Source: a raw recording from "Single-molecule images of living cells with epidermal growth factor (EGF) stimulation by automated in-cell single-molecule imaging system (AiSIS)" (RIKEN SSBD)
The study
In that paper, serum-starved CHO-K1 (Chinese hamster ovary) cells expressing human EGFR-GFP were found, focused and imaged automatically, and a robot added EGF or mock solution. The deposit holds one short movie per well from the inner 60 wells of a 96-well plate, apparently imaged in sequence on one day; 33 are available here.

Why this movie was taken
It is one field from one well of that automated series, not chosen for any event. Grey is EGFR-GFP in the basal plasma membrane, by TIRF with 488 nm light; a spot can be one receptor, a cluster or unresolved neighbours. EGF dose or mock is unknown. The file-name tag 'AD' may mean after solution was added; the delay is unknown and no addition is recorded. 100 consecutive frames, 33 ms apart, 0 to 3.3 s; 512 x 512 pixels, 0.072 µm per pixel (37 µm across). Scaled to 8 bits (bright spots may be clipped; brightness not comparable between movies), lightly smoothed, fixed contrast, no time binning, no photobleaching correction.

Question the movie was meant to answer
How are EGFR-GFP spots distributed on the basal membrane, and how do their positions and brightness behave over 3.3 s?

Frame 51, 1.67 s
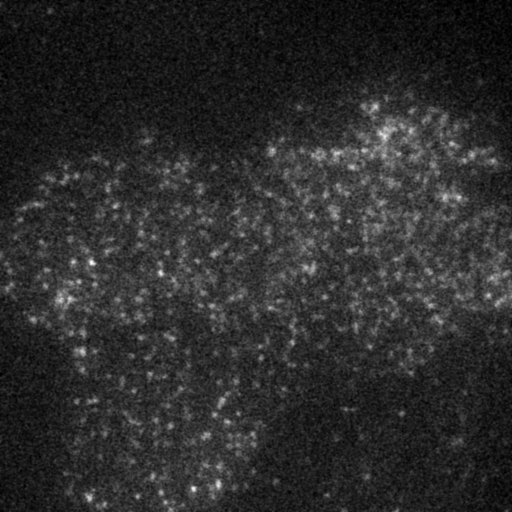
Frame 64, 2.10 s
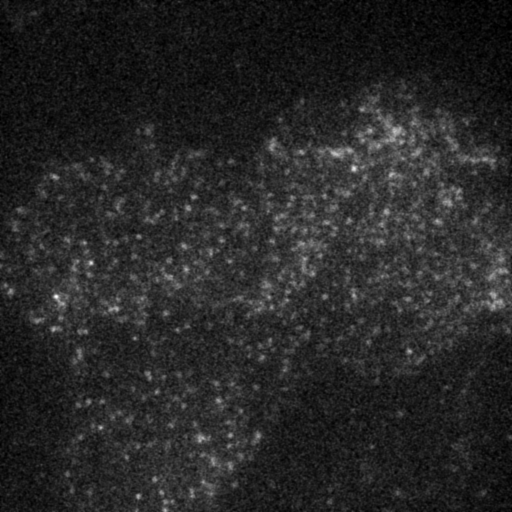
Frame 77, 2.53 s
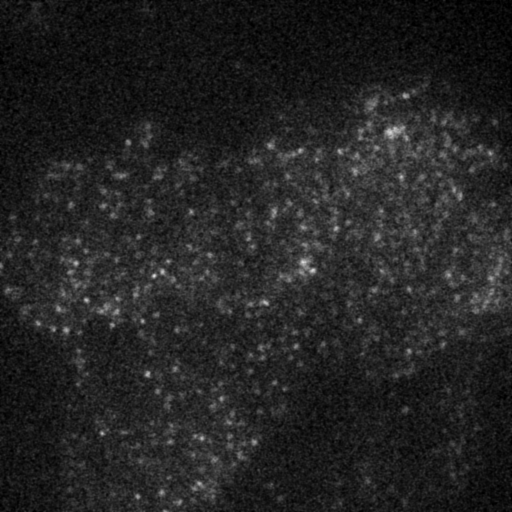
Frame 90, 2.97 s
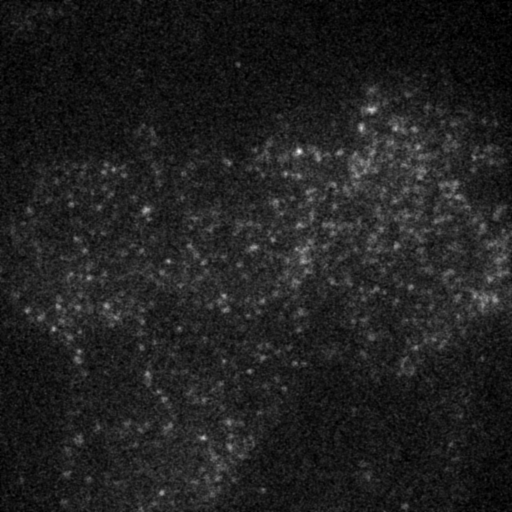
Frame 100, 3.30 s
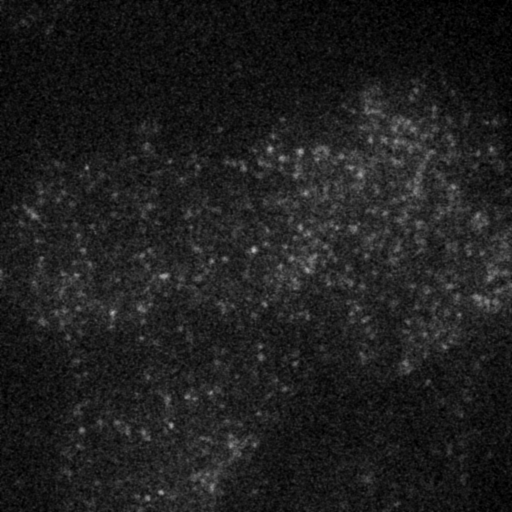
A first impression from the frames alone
The same membrane site gains a compact EGFR core three times in 1.5 s. Frames: EGFR-GFP forms a tight bright group here at about 1.6-1.9 s, 2.2-2.6 s and 3.0-3.1 s and loosens each time, at positions within about 0.5 µm. In the second episode local signal rises by about a quarter while the footprint fades. Knowledge: bleaching cannot brighten a site, and free diffusion would blur a cluster of this size within a fraction of a second. Inference: a reusable trap that fills and empties, or a fold or cell contact that repeatedly dips toward the glass. The site lies in a patch that was dense from the start, which raises the chance of random gatherings. Three episodes are too few to call it periodic.

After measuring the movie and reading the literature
A crowded receptor patch brightens and dims repeatedly
In one movie, a half-micrometre spot within a lastingly receptor-rich patch of membrane brightened and dimmed about three times in 1.5 seconds, but receptors wandering at random through a crowded patch can produce similar flicker, so no trap is shown.

The decisive tests of cause cannot be run: there is no membrane dye, second TIRF angle, clathrin marker or other movie, and receptors were not tracked. What follows concerns one site in one movie.

The flicker is real. Near the middle of the footprint lies a patch that is rich in EGFR-GFP from the first frame and becomes relatively richer as the rest bleaches, from 1.7 to about 2.8 times the footprint mean; only 2 of 3283 grid sites match that late value. On top of this the signal rises and falls. The strongest rise, about frames 65 to 74, takes it from 71 to 109 while the footprint fades and membrane beyond 0.7 µm stays level or falls. Odd and even frames show it separately, so averaging did not make it. But the first episode is double, the third short, the core shifts by up to 0.7 µm, its size hardly changes and the patch never empties. 'Forms and loosens three times' should read 'a lasting dense patch that flickers'.

Is the flicker more than chance? The disc holds roughly ten to twenty spot equivalents (inference), and published EGFR diffusion would refill it in about 0.4 to 1.2 s. At fixed centres, 32 of 122 equally dense sites rise as much, which meets the reader's own refutation test for a single rise. The stricter test goes the other way: no other grid point, 0 of 701, combines so large a rise with three peaks. This site was picked because it stood out, so the fair comparison is with whole fields. In free-diffusion simulations matched to the real upper tail, 5 of 15, 6 of 15 and 9 of 16 fields contain a site as extreme; at this exact place it is rare, 2 of 61 full fields and 0 of 360 cropped runs. A more uniform-brightness model gave 0 of 29 fields but fluctuated too little. Chance is adequate, not proven.

The lasting excess is a separate matter. The right part of the footprint bleaches more slowly, and the site is near that border. I infer that two cells or sheets may meet there. Extra or vertically moving membrane would brighten a patch, as published work shows. Topography and receptor capture cannot be separated with one colour.

The passages read from the source-group paper report pooled mobility, not such a site. Nearest is recurrent hotspots of syntaxin; brief EGFR confinement is known. What is left as new is one untracked example, most simply a density fluctuation in a dense patch.

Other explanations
1. Membrane topography (fold, ruffle or cell-cell edge, extra membrane or membrane dipping toward glass), about 27%. For: the site is near a boundary across which bleaching differs (left 26%, right-middle 37% of signal remaining), perhaps two abutting or overlapping cells (inference); smoothed late/early ratio 1.36, top 4% of footprint pixels. In episode 2 disc 10th percentile, median and maximum all rise about 1.3-1.37 times, as dipping would give, though added blurred molecules could too. About 35 nm would suffice for an assumed 100 nm decay depth; T-cell microvilli move about 67 nm in 1 s. Against: the core shifts, and nothing tests membrane amount. It may explain the dense patch while chance explains the flicker.
2. Reusable receptor trap (clathrin, tetraspanin, cytoskeleton), about 10%. For: recurrence, a lasting excess growing against the ring (1.45 early, 1.9 late), and no other real site matching both criteria. Against: no capture seen, core shifts up to 0.7 µm, never empties, chance fields match it. 
3. Blinking or meeting of a few bright oligomers as sole cause, about 5%; contributes at f91.
4. Global artefact (focus, lamp, drift, clipping, splice), under 3%: outer rings and footprint do not follow.

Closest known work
PMC10250379 (opened, passages) is the nearest: syntaxin1a/Munc18-1 hotspots where clusters recur in one place. Same: recurrence at one site. Differs: other proteins, radius about 80 nm, apparent lifetimes 10-16 s, tracked molecules; here about 0.5 µm and 0.2-0.5 s without tracks. Left as new: only a single untracked EGFR example.
PMC4648588 (opened, passages): EGFR switches between free, confined and immobile states lasting about 0.5-1 s and gathers in clathrin-coated pits; the passages read do not report one site refilling.
PMC11217499 (opened, passages): topography makes randomly spread proteins look clustered, and a membrane dye tells them apart. Same ambiguity; other proteins.
PMC4361759 (opened, passages): TIRF brightness flicker from vertical motion of T-cell microvilli. Same optical effect; other cell.
PMC6076334 (opened, passages): same system, pooled diffusion.
PMC10170156 (not opened, abstract opening): EGFR confinement in tetraspanin nanodomains.

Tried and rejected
Focus, lamp, drift, clipping and repeated-frame artefacts. Library drift routine failed on its version, replaced by Fourier cross-correlation. First nulls fluctuated too strongly (median rise 25-39, real 17.8) and are not used. Nulls in checks were compared with the real field's spread; no single model matches median, upper tail and peak count together (real 18.5, 40.4, 23 sites with >=3 peaks). Positive control: six injected molecules in three bursts at the site gave >=3 peaks in the 8 of 12 runs printed (rise 36-52), against 0-2 peaks in the 8 uninjected runs printed. Spot counting in the disc was uninformative because spots overlap.

